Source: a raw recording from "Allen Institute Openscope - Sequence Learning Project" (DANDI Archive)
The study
Head-fixed mice on a running wheel passively watch three 2 s natural movie clips (A, B, C) while two-photon microscopy images four visual cortical areas at two depths each. Random-order sessions come before and after training in the fixed order A-B-C. The study asks whether cortical neurons come to predict a learned sequence.

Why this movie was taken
It is one of many recordings, not chosen for its content, so it may be uneventful. It is from a training session (repeats 409-419 of 500, 41 min in; 2 earlier training sessions) of awake female mouse 677038, 113 days old, Cux2-CreERT2;Camk2a-tTA;Ai93. Upper-layer excitatory neurons express GCaMP6f, which brightens when a cell fires. Area LM, 178 µm deep. Left: fluorescence, fixed contrast. Right: same field as dF/F against each pixel's median in this clip, 0% (black) to +33% (white), so steady brightness does not show. Flickering speckle is noise. 142 frames over 59.26 s, about 0.42 s apart, each averaging 4 raw frames; smoothed, motion-corrected by the authors; bleaching not corrected. Pixels 1.21 µm. Clips run back to back: C at 0.7 s, A 2.7, B 4.7, and so on every 2 s. Mean running speed is 0 cm/s until 48 s, then -1 to 2.

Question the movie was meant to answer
Does any cell's fluorescence change during the clip sequence, and if so, where, when, and in any relation to A, B or C?

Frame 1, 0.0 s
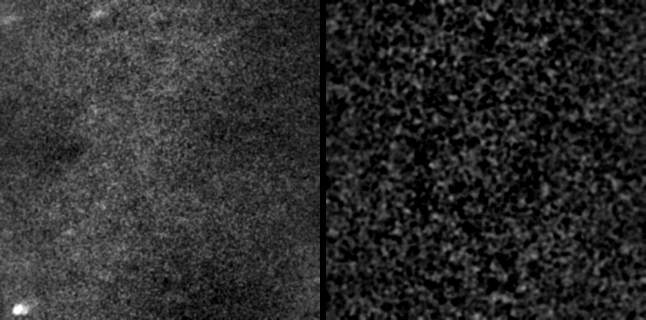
Excitatory neurons of upper cortical layers in LM, a higher visual area that receives much of its input from primary visual cortex, carry GCaMP6f here. When such a neuron fires, calcium enters through voltage-gated channels and binds the sensor, which brightens within tens to hundreds of milliseconds and fades over roughly a second or less. At 0.42 s per frame, a burst should therefore show as a cell body, about 10 µm across, glowing for one to a few frames, while single spikes may be lost in the noise. In other work, superficial visual neurons fire sparsely and selectively to natural movies. The experiment asks whether cells in a mouse already trained on A-B-C follow a particular clip, or anticipate the next one.

Right now the mouse is standing still and clip B is in its last 0.7 s, yet the population looks quiet: dF/F shows only fine speckle, with no soma-sized patch standing out. Most neurons are so dim at rest that they merge with the surrounding neuropil, and the dark area within it is probably a vessel's shadow. One compact body near the field's corner is bright but close to its own median, so its brightness does not indicate a burst; it may be a sensor-filled cell or autofluorescent material.

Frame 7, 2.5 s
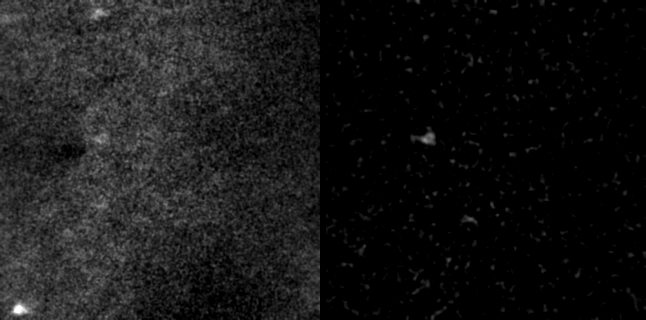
A few LM neurons probably fire briefly and separately around clip C, not as a population wave. As B ends (0.4 s) a soma-sized patch between the probable vessel and the field's centre brightens faintly. About 1 s into C (1.7 s), two soma-sized spots in the upper part of the field brighten, with a fainter one low near the steadily bright body, then all are lost in the noise one frame later. At 2.5 s a different cell, beside the dark probable vessel, stands out in both fluorescence and dF/F. A few spikes opening calcium channels could explain such small, short signals, although single-frame spots this faint remain tentative.

The last cell brightens about 0.2 s before A begins, which leaves little or no time for a response to A. It could be driven by late C, anticipating A, or firing spontaneously; only repeats can separate these. The whole field falls below its median meanwhile, and the probable vessel's shadow falls by as much as bright tissue. That is how light from the stimulus screen adds to an image; quieter neuropil would dim bright tissue more. The tissue's fine texture keeps its contrast, so a focal shift is unlikely. The mouse is not running, so locomotion does not explain the cells.

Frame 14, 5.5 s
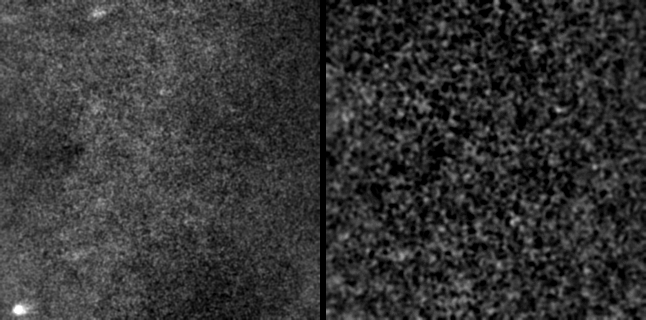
Three separate LM neurons probably fire together about 0.7 s into clip A (3.4 s): one at the field's edge, beyond the probable vessel, and two in its lower half stand out as soma-sized dF/F patches, faintly matched in fluorescence. A fourth, fainter patch near the opposite edge joins them. Most surrounding tissue stays dim, so this looks like sparse activation, perhaps of cells sharing a preference for a feature in A. All are lost by 4.2 s, as expected if short bursts end and calcium is cleared. The cell that brightened in late C has already faded by 2.9 s, so it shows no sustained response to A.

The whole field also rises at 2.9 s, drops by 4.2 s and climbs again to 5.5 s, 0.8 s into B, without any clear cell. The probable vessel's shadow follows by the same amount while the tissue's texture stays equally sharp, so stimulus-screen light is the likeliest cause, not shared neuropil activity or axial movement. One pass cannot tie the cells to a feature of A.

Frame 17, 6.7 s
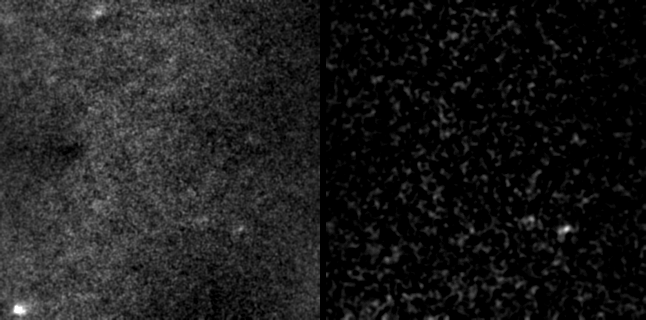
One LM neuron, probably with a fainter neighbour, fires as clip B gives way to C. At 6.7 s its soma-sized patch in the lower half of the field stands out in both fluorescence and dF/F, having been absent at 6.3 s. Because the tissue around it falls below its median in the same frame, a field-wide rise in light cannot explain the signal. Spike-driven calcium entry is the likeliest cause, and the unchanged texture of the tissue argues against a focal shift.

The timing sits on the clip boundary, so late B, expectation of C, or spontaneous firing all remain possible. Each frame averages about 0.4 s, so an early response to C is not excluded either. At 6.3 s, 1.6 s into B, a weaker spot near the probable vessel brightens for one frame. It lies where a faint patch appeared at 0.4 s, also late in B, so it may be one neuron repeating.

The field has now dipped at 2.5, 4.2 and 6.7 s, near clip ends, which points to a cycle of screen light tied to the clips.

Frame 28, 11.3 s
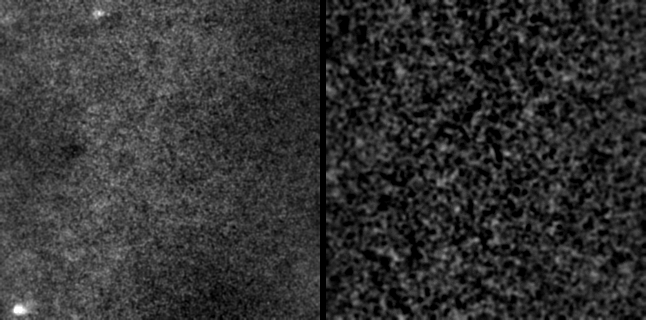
A different LM neuron fires about 0.9 s into clip C (7.6 s): a compact soma low in the field, near the steadily bright body, stands out in both fluorescence and dF/F well above a general rise, and is gone by 8.4 s. It lies where a faint patch appeared about 1 s into the previous C, so the two may be one cell. The pair active at the B-C boundary is already lost at 7.6 s, so activity has passed to another cell rather than persisted. That fits sparse, brief spiking, and the delay allows for a visually driven response to C.

At 8.4 s, late in C, a faint spot appears beside the probable vessel, in the place where a cell brightened late in the previous C. It is probably the same cell repeating, though little above noise. At 9.2 s, 0.5 s into A, two members of the earlier A group, the edge cell and the faint one near the opposite edge, brighten weakly; the other two do not.

The field dips again at 8.4 and 10.5 s and rises by 11.3 s, early in B. The probable vessel's shadow changes as much as the tissue, so screen light explains the cycle better than shared neuropil activity.

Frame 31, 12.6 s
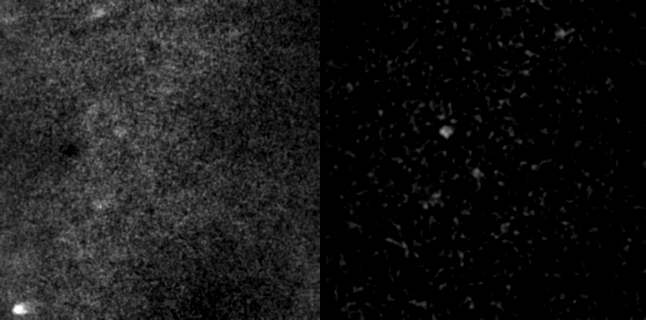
One LM neuron, probably with two or three weaker companions, fires as clip B ends. At 12.6 s, about 0.2 s before C, a compact soma between the probable vessel and the field's centre stands out in both fluorescence and dF/F; at 12.2 s it was barely above noise. Fainter soma-sized patches appear below it and in the upper part of the field. The main cell is not the stronger one of the previous B-C boundary, but it sits where a weaker spot brightened at 6.3 s, and at 0.4 s before that, so one neuron has probably marked three B endings. Late B, anticipation or spontaneous firing could drive it; a response to C itself is unlikely, since the cell starts before C. Earlier, 1.1 s into B (11.8 s), another spot brightens for one frame and remains tentative.

The field falls far below its median at 12.6 s, again at a clip end. The probable vessel's shadow, which should lack sensor, darkens by the same amount, favouring lost screen light over quieter neuropil. The tissue's texture stays as sharp as before, so the cell is not simply coming into focus.

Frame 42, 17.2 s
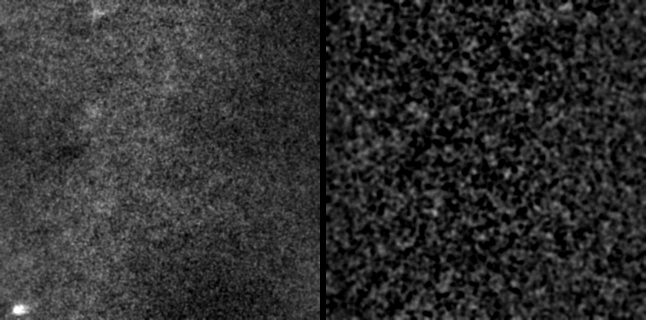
One LM neuron probably fires again about 0.6 s into clip C (13.4 s). Its soma, low in the field near the steadily bright body, stands out in fluorescence and in dF/F above a general rise. A cell in the same place brightened 0.9 s into the previous C, and faintly 1.0 s into the first, so this is the first good candidate for a clip-locked response. The delay allows visual drive by a feature in C, although three passes, one of them weak, could still be coincidence. In a random-order recording of this field 21 days earlier, a soma in the matching place fired in most Cs and not in A, B or grey at that phase, which favours drive by C. Its glow is lost by 14.3 s, as expected after a short burst.

The neuron that fired just before C is indistinct by 13.4 s. During A (15.1 to 16.4 s) no cell clearly responds, and the earlier A group does not return, weakening the idea that A reliably drives it.

The field falls late in C and in A (14.3, 16.4 s) and rises early in B (17.2 s), when the probable vessel's shadow also lightens. That again favours screen light over neuropil activity, and the faint patch beside the shadow at 17.2 s remains tentative.

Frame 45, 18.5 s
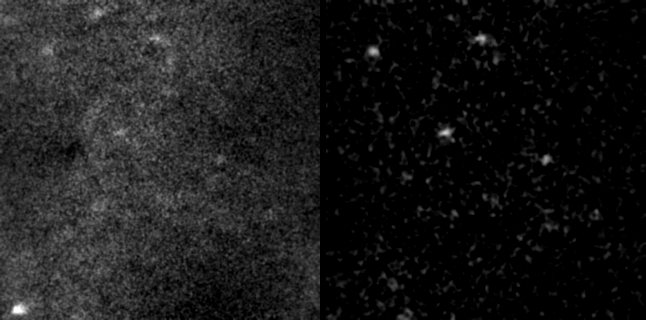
At least four LM neurons fire in the last second of clip B, the clearest group activity so far. One cell high in the field leads: visible 0.9 s into B (17.7 s), it is bright at 18.1 s and fading by 18.5 s, a rise and decay that suits a short burst loading GCaMP6f with calcium. By 18.5 s three more somata stand out in dF/F and, more faintly, in fluorescence, even though surrounding tissue falls below its median as the screen light drops.

All four precede C, so late B could drive them, or they may anticipate C or share a spontaneous event. One lies between the probable vessel and the field's centre, exactly where a cell marked the previous B ending clearly and the two before it faintly. That makes a recurring late-B neuron likely. In a random-order recording of the same field 21 days earlier, before training, a soma in the matching place also fired late in most Bs, whether A, another B or grey came next. That favours drive by a feature of late B over a learned expectation of C. The patch beside the vessel at 17.2 s did not persist.

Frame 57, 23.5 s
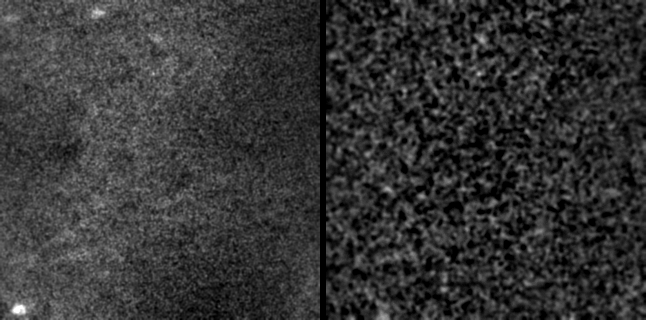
The group of LM neurons active at the end of clip B falls silent quickly. By 19.3 s, 0.5 s into C, only the cell near the top of the field still glows faintly, either from calcium still clearing or from a few further spikes. The other three are lost in the noise, so the group does not sustain a response into C.

At 19.3 s the soma low in the field, near the steadily bright body, brightens weakly in dF/F, in the same place as 0.9 and 0.6 s into the previous two C clips. It has now fired in three consecutive passes, after a faint sign in the first C, strengthening the case for visual drive by C. At 19.8 s, 1.0 s into C, a second weak soma-sized spot high in the field matches one seen 1.0 s into the first C, so it may also be driven by C.

No cell clearly responds during A (21.0 and 21.9 s). The field dips at 20.2 and 22.7 s without revealing somata, so dimming alone does not produce the cell signals seen earlier. By 23.5 s, 0.7 s into B, the whole field rises again, as in earlier Bs; the top cell may be brightening with it, but only tentatively.

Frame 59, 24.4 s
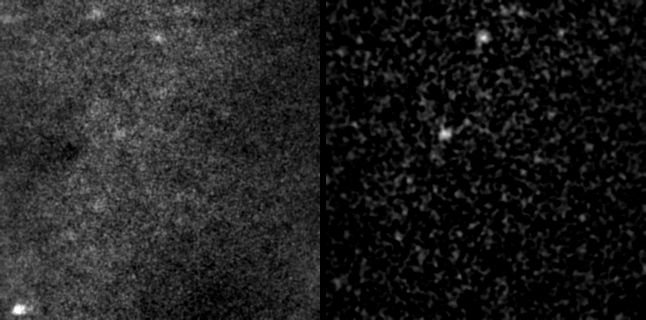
LM neurons fire in overlapping succession during late B, repeating part of the group seen in the previous B. The cell high in the field, only tentative at 23.5 s, is distinct at 24.0 s and stronger at 24.4 s, 0.4 s before C, so the earlier hint was probably real. A second soma below it flares at 24.0 s, with a weaker patch in the lower half, but both are lost by 24.4 s. Then the cell between the probable vessel and the field's centre lights up.

That last cell sits in the same place as the ones at 12.6 and 18.5 s, and as the fainter spots at 0.4 and 6.3 s, so it has marked every B ending so far, twice only weakly. A recurring feature of late B could drive it; within this fixed order, anticipation of C would look the same. It begins before C starts, so it is not a response to C. The exchange of cells between 24.0 and 24.4 s is not a focal shift, since the tissue keeps its texture and the top cell stays bright throughout. Real calcium entry into successive neurons explains it better.

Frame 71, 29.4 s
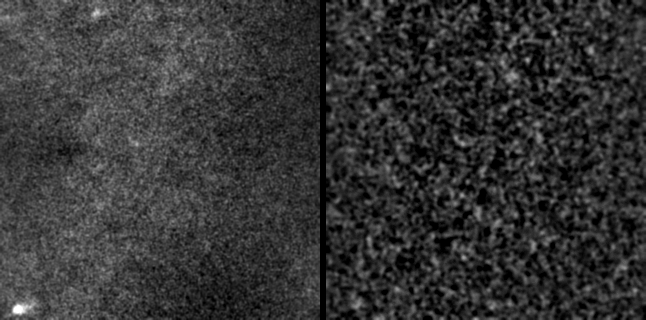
Two members of the early A group return in clip A, after single LM neurons fire in C. At 27.3 s, 0.5 s into A, the cell at the field's edge beyond the probable vessel and the one near the opposite edge brighten together, as they did at 3.4 s and weakly at 9.2 s. A recurring feature of A could drive them, although they were silent in the two As between. Other A cells follow: one beside the probable vessel at 27.7 s, 0.9 s into A, and a neighbour about 30 µm away at 28.6 s, 0.2 s before B. This last soma sits where a cell brightened late in the first two Cs, so it has fired near the ends of two different clips, and a single clip's feature does not explain it.

The two late-B cells are silent by 25.2 s, 0.4 s into C, so again their activity does not carry over. The recurring low C cell is barely above noise at 25.6 s. At 26.1 s, 1.3 s into C, a cell in the upper field flares strongly. Its elongated signal suggests a soma with part of a dendrite, or an adjoining neighbour, and it is lost by 26.9 s. By 29.4 s the field rises early in B with no clear cell.

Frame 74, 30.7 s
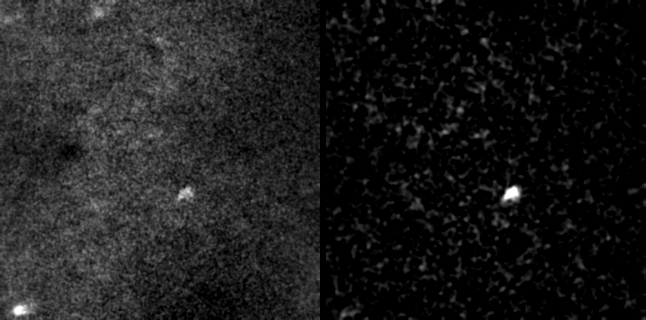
One LM neuron fires strongly at the B-C boundary, giving the largest event of this stretch. At 30.7 s a compact soma just below the field's centre exceeds the dF/F ceiling of +33% and stands out in fluorescence, though it was indistinct at 30.3 s. So abrupt a rise suits a burst of spikes loading GCaMP6f with calcium. The tissue around it dims, as at earlier B endings, but that follows the screen light and cannot produce a rise in one cell.

A faint patch in the same place at 29.8 s, 1.0 s into B, and another at 24.0 s in the previous B might be weaker earlier firing, but remain tentative. The cell is not the one noted at 6.7 s, which lies about 80 µm away, so this boundary recruits different neurons on different passes. Late B, anticipation of C or spontaneous firing could each explain it, and because each frame averages about 0.4 s, a fast response to C is not fully excluded.

The earlier late-B pair returns only weakly: at 30.3 s its top cell and the cell between the probable vessel and the field's centre are both barely above noise. The neurons therefore keep their timing while their response size varies from pass to pass.

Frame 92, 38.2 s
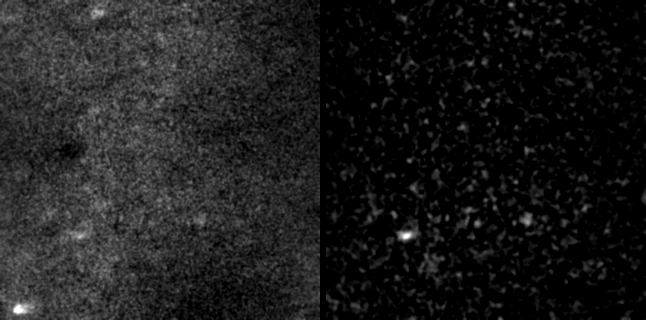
LM activity passes between different neurons over one full pass of the sequence, and the recurring C cell returns. At 31.5 s, 0.7 s into C, the soma low in the field near the steadily bright body brightens strongly, at its usual phase. It is lost by 31.9 s, when an elongated patch about 30 µm away is a separate structure. Also at 31.9 s, 1.1 s into C, an upper-field cell brightens where one flared 1.3 s into the previous C. The cell that fired at the B-C boundary is dark by then, so it does not sustain a response.

In A, a soma in the lower half brightens weakly at 33.6 s. At 35.7 s, 0.9 s into B, a cell near the field's top edge brightens; it was already visible in fluorescence, so it probably has a higher resting signal. The usual late-B cells stay nearly silent; only the site active at 6.7 s stirs faintly at 36.6 s.

The next C recruits others. At 37.4 s two upper-field somata brighten, one of them lasting to 37.8 s, while the recurring C cell is silent. At 38.2 s, 1.4 s into C, a soma below the probable vessel brightens strongly with a weaker companion farther across. Late C could drive both; anticipation of A or spontaneous firing remains possible.

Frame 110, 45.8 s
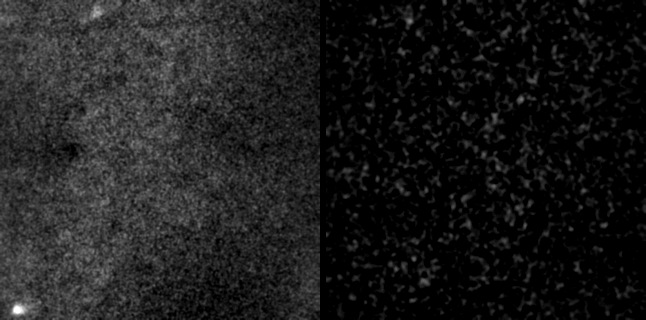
The late-B neuron between the probable vessel and the field's centre fires again, and two other cells follow in C. At 42.4 s, 1.6 s into B, that soma stands out clearly for one frame, after missing the previous B. Its timing matches its earlier firing, so the link to late B survives a skipped pass.

A cell at the field's edge, across from the steadily bright body, then fires about 0.5 s into C. At 43.3 s it stands out sharply in both fluorescence and dF/F, and is lost by 44.6 s, as expected after a short burst. Its elongated signal may include a proximal dendrite, and the delay allows visual drive by C, but no such cell appeared in earlier Cs. At 43.7 s a third soma, close to the steadily bright body, brightens for one frame. It is not the recurring C cell, which stays silent for a second C in a row and is therefore unreliable.

The pair active late in the previous C is already silent 0.7 s into A (39.5 s), and no soma responds at 45.8 s. A diffuse patch high in the field during B (42.0 s) remains tentative. The field dips at 40.8 s, brightens at 42.0 s with the probable vessel's shadow and falls again at 44.6 s, as screen light would.

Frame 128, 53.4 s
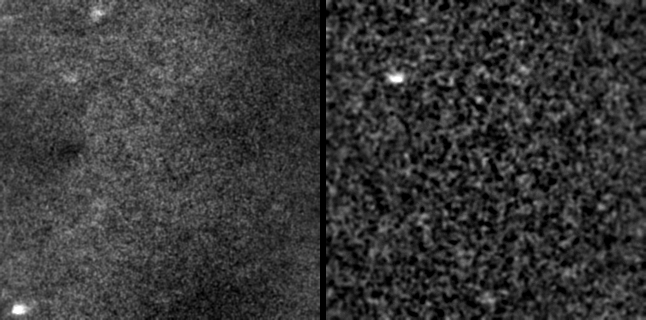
At least four LM neurons fire in late B (48.3 s), and a partly different set follows 0.8 s into C (49.6 s). The cell high in the field is active from 48.3 s, peaks at 48.8 s as C begins, and is still bright at 49.6 s, so this time a late-B cell does not fall silent at C. Two low somata near the steadily bright body are bright at 48.3 and 48.8 s and dark by 49.2 s. At 49.6 s the recurring C cell, about 20 µm from the nearer of them, fires in its usual place, regaining support after two silent Cs.

The elongated edge cell from 43.3 s also returns at 49.6 s, making visual drive by C plausible. The mouse begins slight wheel movement around 48 s. In other work movement and arousal do not simply excite LM: arousal hyperpolarizes it on average [PMC5883328], and the effect of running varies between visual areas [PMC8967903]. Movement is therefore only one possible contributor.

By 50.9 s these cells are lost. At 51.7 s, 0.9 s into A, a lower-half soma fires strongly where one of the early A group fired at 3.4 s. A soma slightly offset from the top cell, probably its neighbour, follows 1.3 s into A (52.1 s), and another fires strongly 0.6 s into B (53.4 s).

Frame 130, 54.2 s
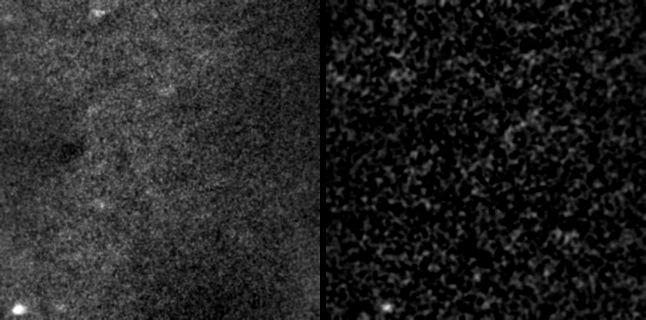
The LM neuron firing in mid-B stays active briefly before activity passes to other cells. At 53.8 s, 1.0 s into B, its soma is still strongly bright in dF/F and looks two-lobed, so it probably fired further spikes, perhaps with an adjoining neighbour. A weaker soma across the upper field joins it for that one frame, in the place where one flared at 24.0 s, 1.2 s into an earlier B, so it may be the same cell at a similar phase. By 54.2 s the second cell is lost and only a faint trace remains of the first, which fits calcium clearing after a short burst.

At 54.2 s, 0.6 s before C, a soma low in the field beside the steadily bright body stands out in both fluorescence and dF/F. It matches the nearer low soma seen at nearly the same phase of the previous B, making drive by late B more plausible; anticipation of C remains possible. It lies about 20 µm from the recurring C cell, so the two are separate neurons with different timing. Slight wheel movement could contribute.

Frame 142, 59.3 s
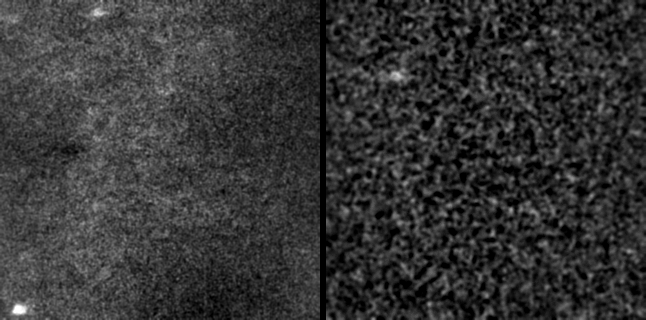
LM activity again passes between single neurons, with several repeats of earlier timing. At 54.6 s, late in B, the low soma is still active, and a soma high in the field joins it where members of the late-B groups fired at 18.5 and 48.8 s. Both are lost by 55.1 s. At 55.5 s, 0.7 s into C, the recurring C cell gives its strongest event, still fading at 55.9 s. The same low handover spanned the previous B-C boundary, so ordered visual drive by the clips is plausible. A soma in the lower half also brightens at 55.9 s; it is nearly 60 µm from the one noted late in C at 38.2 s, so it is a different cell.

At 58.0 s, 1.2 s into A, the top cell's neighbour fires at nearly the same phase as at 52.1 s. At 58.4 s, 0.4 s before B, a soma near the far edge stands out; late A, anticipation of B or spontaneous firing could explain it. At 59.3 s, 0.5 s into B, the cell from 53.4 s brightens again, so it has fired at nearly the same phase of two consecutive Bs. A soma in its place fired in every B of a random-order recording 21 days earlier, which favours drive by B, although most Bs here passed without it.

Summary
Upper-layer excitatory neurons in LM receive processed visual input. When one fires, calcium enters through voltage-gated channels and GCaMP6f brightens. Over about 59 s the population stayed sparse: single somata, or groups of up to about five, flared for one to a few frames and then faded, as short bursts with calcium clearance would. No population-wide wave of cell activity was seen. The second half of B held about 22 of 59 clear soma detections in a sixth of the frames. One soma between the probable vessel and the field's centre brightened near the end of seven of ten Bs (0.4, 6.3, 12.6, 18.5, 24.4, 30.3 and 42.4 s; three faint). A top cell fired there at 17.7-18.5, 24.0-24.4, faintly at 30.3, and at 48.3-49.6 s. A low cell fired 0.6-0.9 s into C at 7.6, 13.4, 31.5, 49.6 and 55.5 s, and weakly at 1.7, 19.3 and 25.6 s. Part of one A group recurred (3.4, weakly 9.2, 27.3 and 51.7 s). The whole field also rose and fell with each clip, equally in the vessel's shadow and in tissue, without loss of focus. The same cycle appears in area AM of this mouse, so it is stimulus-screen light. Firing preceded the slight wheel movement around 48 s.

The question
Yes, some cells change, and a few follow particular clips. The low cell fired in C in eight of ten passes (three weak), and at no other phase; the soma near the vessel marked the end of B. Both repeats exceed what shuffling each pass in time produces. Responses are unreliable: the C cell missed 37.4 and 43.3 s, and the late-B cell missed 36.6, 48.3 and 54.2 s. Most other cells fired once or twice, which cannot be separated from chance. In a random-order recording of the same field 21 days earlier, before training, somata in matching places kept their preference: the low cell fired in six of nine Cs, the late-B cell in four of six Bs whether A, B or grey followed, and one A cell in most As. That favours drive by the clip itself over anticipation of C for these cells. It does not show what training changed.

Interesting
1. The late-B soma is probably driven by a feature of B rather than predicting C, because it fired late in B before training too. Confidence is moderate: cells were matched by position across 21 days, with few repeats. Traces over all 500 repeats, and B followed by C against B followed by other clips in the random-order sessions after training, would test it. In V1, neurons answer natural movies with sparse, well-timed episodes whose strength varies over weeks [PMC8397750], which this resembles.

2. Some cells differ between sessions. The top cell fires late in B here but showed nothing in six random-order Bs, whereas a cell active at 53.4-53.8 and 59.3 s fired in all six of those Bs but in only two here. Training, drift of responses, or a slightly different plane could explain this. Confidence is low. Tracking both cells through every session, with z-stacks to match the depth, would separate these.

3. Two compact bodies, in one corner and near the top edge, stay bright throughout and were already bright 21 days earlier. The top-edge one brightened further at 35.7 s, so it is probably a living neuron with a high resting signal; the corner one may be overfilled, unhealthy or autofluorescent. Confidence in the persistence is high, in the causes low. Emission spectra and a z-stack would distinguish these.

